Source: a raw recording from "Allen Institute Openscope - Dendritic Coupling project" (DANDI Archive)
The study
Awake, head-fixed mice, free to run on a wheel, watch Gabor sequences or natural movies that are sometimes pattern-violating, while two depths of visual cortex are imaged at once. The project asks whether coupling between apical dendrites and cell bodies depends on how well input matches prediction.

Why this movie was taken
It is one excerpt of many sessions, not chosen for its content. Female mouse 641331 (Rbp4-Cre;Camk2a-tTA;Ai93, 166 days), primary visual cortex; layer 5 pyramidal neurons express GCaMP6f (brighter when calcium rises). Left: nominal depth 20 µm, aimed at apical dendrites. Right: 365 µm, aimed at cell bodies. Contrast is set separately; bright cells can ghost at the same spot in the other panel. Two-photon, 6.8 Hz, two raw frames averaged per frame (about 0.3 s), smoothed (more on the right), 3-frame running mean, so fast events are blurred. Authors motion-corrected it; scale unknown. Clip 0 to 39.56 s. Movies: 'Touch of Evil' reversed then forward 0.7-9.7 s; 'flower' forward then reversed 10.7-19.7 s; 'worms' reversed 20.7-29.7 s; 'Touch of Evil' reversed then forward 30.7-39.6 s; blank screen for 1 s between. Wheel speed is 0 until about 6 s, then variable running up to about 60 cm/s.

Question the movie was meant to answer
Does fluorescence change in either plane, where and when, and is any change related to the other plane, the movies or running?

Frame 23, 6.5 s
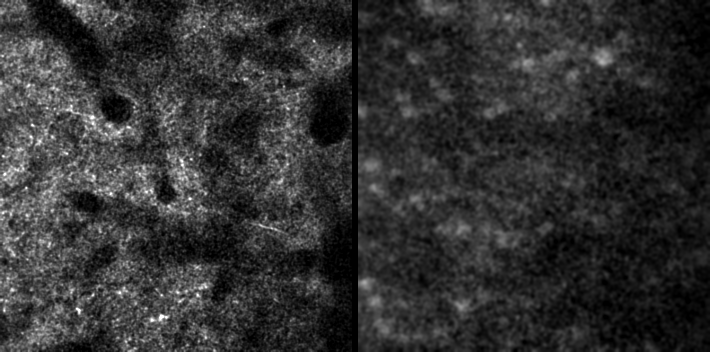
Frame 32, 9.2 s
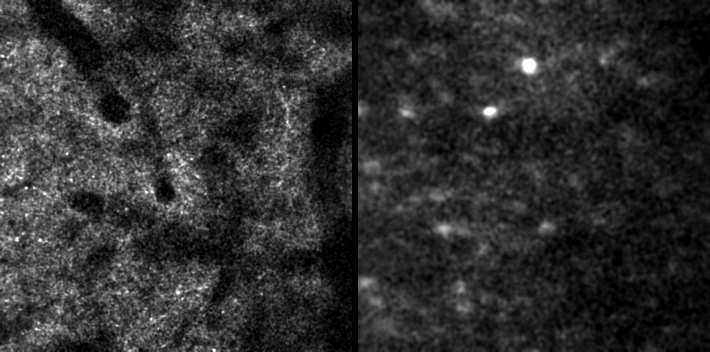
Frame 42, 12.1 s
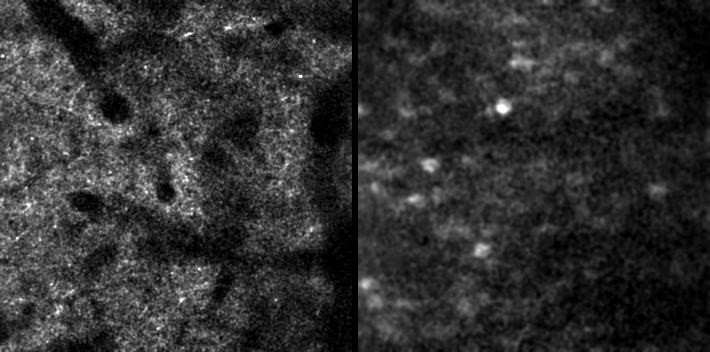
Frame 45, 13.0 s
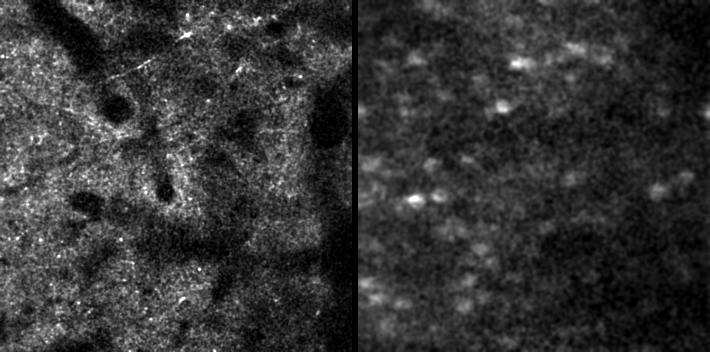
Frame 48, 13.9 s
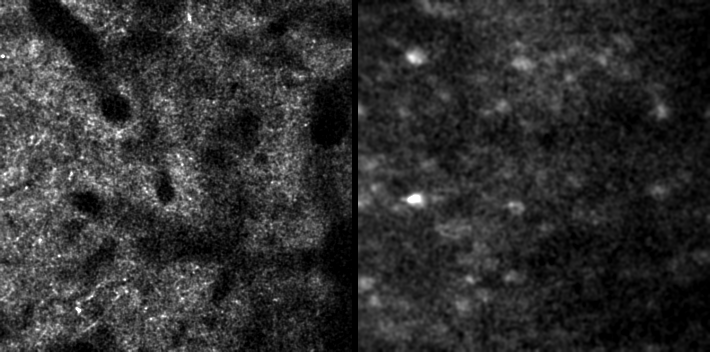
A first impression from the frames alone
Tuft brightening follows each presumed playback reversal and is absent at the same point of the film without one. Seen: the two broadest shallow events begin near 5.9 s and 15.4 s, and short upper-edge segments appear at 35.4-36.0 s. If the mixed-direction films switch halfway, the switches fall near 5.2, 15.2 and 35.2 s. 'Worms' plays in one direction only, and no broad tuft event appears around 25 s. The notes treated these times separately. Established: tufts receive feedback, and the project asks about pattern violations. Inference: apical dendrites might respond to reversed motion order. Against this, the latencies differ (about 0.7, 0.2 and 0.2 s), the third event is small and local, running starts near the first, vessel borders shift in the first two, and the 12.1-13.0 s dendrite event has no reversal.

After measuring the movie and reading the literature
Tuft flashes are not shown to follow film reversal
Fine upper branches of deep nerve cells do light up near three moments when a film presumably changes direction, but across eight such moments in four recordings they did so no more reliably than at mid-film moments without a change, while all six starts of running had such a flash nearby.

The deciding test, averaging around recorded switch times with matched running, cannot be run: those times are not in the record. What can be tested, using halfway as the switch, does not support the claim.

Layer 5 pyramidal cells send tufts to the cortical surface, where feedback arrives. The reader proposed that tufts brighten when playback changes direction. The brightenings are real: thin branches light near 6.2-7.1, 12.1-13.3, 14.5-16.3 and, weakly, 35.4-36.3 s. Shifts stay within 0.2 pixel and vessels are steady. Averaging blurs onsets by about 0.3 s but does not make branches.

Three of four lie near presumed switches, but the fit is loose. The first half-rises over a second late. Parts of the largest half-rise at 14.3 s, before 15.2 s. The third is three short segments. The 12-13 s event has no switch. None of three starts of reversed playback is answered. The two 'Touch of Evil' switches light almost entirely different pixels, although the three switch events share slightly more with each other than with the 12-13 s event. 'Worms' is another film, so it is not the same-point control that was claimed.

Across 8 presumed switches in 4 movies, the mean change ranks at the 54th percentile, against the 50th for 14 one-direction midpoints; joint p = 0.3-0.6. Event onsets follow 3 of 8 switches and 6 of 14 controls at the middle threshold; the looser and stricter thresholds lean towards switches (4/8 against 5/14; 2/8 against 2/14). Power is modest: an event as large as the first one after every outside switch would reach only p = 0.095.

By contrast, 6 of 6 running onsets in 3 movies of 2 mice have a tuft event nearby, against about 3 expected (p = 0.009-0.018; 4 of 6 at the strictest threshold). One is this clip's first event. Another, in the same mouse's forward-only session, is a broad event at 24-25 s without any switch. This test too is post hoc, its speed bins are coarse, and activity does not track speed in every movie (r from -0.16 to 0.64).

I conclude, by inference, that these are ordinary sparse tuft transients, some tied to running or arousal onset. Visual stimulation and locomotion are already published to raise widespread layer 5 tuft signals in V1 (PMC6974354). Apical violation responses are published for Gabor sequences, with dendrites and somata alike at partial flow reversal (PMC10860604).

What survives is one mouse: 3 of 4 switches followed by an onset at two thresholds, 2 of 4 at the third (p 0.03-0.13), including one while motionless. That is a lead, not a finding.

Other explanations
1. Response of tufts to reversal, about 10%. For: three events near three switches; a single dendrite 1.6 s after the same film's switch in the same, motionless mouse; same-mouse onsets 3 of 4 switches at the 70th and 80th percentiles (p = 0.125, 0.034), 2 of 4 at the 90th (p = 0.106), against same-mouse controls 3/8, 3/8, 1/8. Against: latencies 1.1, about 0 and 0.1-0.2 s; B2 begins before its switch; A and C use different branches; 0 of 3 reversed starts answered; the other two mice give 0-1 of 4; two of the three switches return TO the habitual direction.

2. Film content, about 7%. Against: A and C, same film and switch, share almost no pixels. 'Flower' is shown once in this clip, so B1 and B2 are untested.

3. Axial motion or shared brightness as sole cause, about 5%. For: both panels' mean brightness rises together (r = 0.91). Against: stable vessels and shifts, discrete branches with different times. Small axial motion remains untested.

4. Crosstalk from cell bodies, about 3%: bodies are round, the events thin and branching (inference).

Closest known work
PMC6974354 (opened, passages), nearest: layer 5 tufts in awake mouse V1. Same: widespread correlated tuft transients; visual stimulation and locomotion raise tuft signals; branch-specific events rare. Differs: gratings and darkness, no reversal, sparse labelling. Nothing here is left as new beyond it except the untested same-mouse switch pattern.

PMC10860604 (opened, passages): predecessor OpenScope study. Same: layer 5 distal apical dendrites, GCaMP6f, violations including partial reversal of visual flow. Reports apical responses to violating Gabors growing over days, somata and dendrites similar at counter-flow onset, no running or pupil difference at Gabor violations. Differs: no natural movies, planes imaged separately.

PMC10192216 (opened, passages): data descriptor of that study; Gabor and flow only.

PMC9981605 (not opened, search abstract only): expectation violations raise V1 encoding of gratings; not tufts.

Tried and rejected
- Main-clip shift test (p about 0.01 raw): post hoc, not upheld by the other movies.
- Windows of 1, 1.5, 2, 3 s, mean change and maximum: switches are above controls only for mean change at 2 s (0.55 against 0.50) and below in the other seven. Starts of forward films score 0.65-0.68 at 2-3 s, higher than switches.
- Assumed switch fraction 0.2-0.8: main clip highest at 0.4-0.5 (0.75, 0.69), others 0.38-0.60.
- Common tree for all switches: A partly relights at B2 (trace 5.57 then 2.26, z 13), C only weakly (z 4); rejected.
- Positive control: the count finds A, B1, B2 and the 24-25 s forward-movie event seen by eye. Power over 5 switches is modest.
- Not possible: exact switch times, fine wheel speed, pupil, session averages.
- The 9.5 Hz movies were denoised and contrasts differ, so counts are compared as within-movie ranks only.

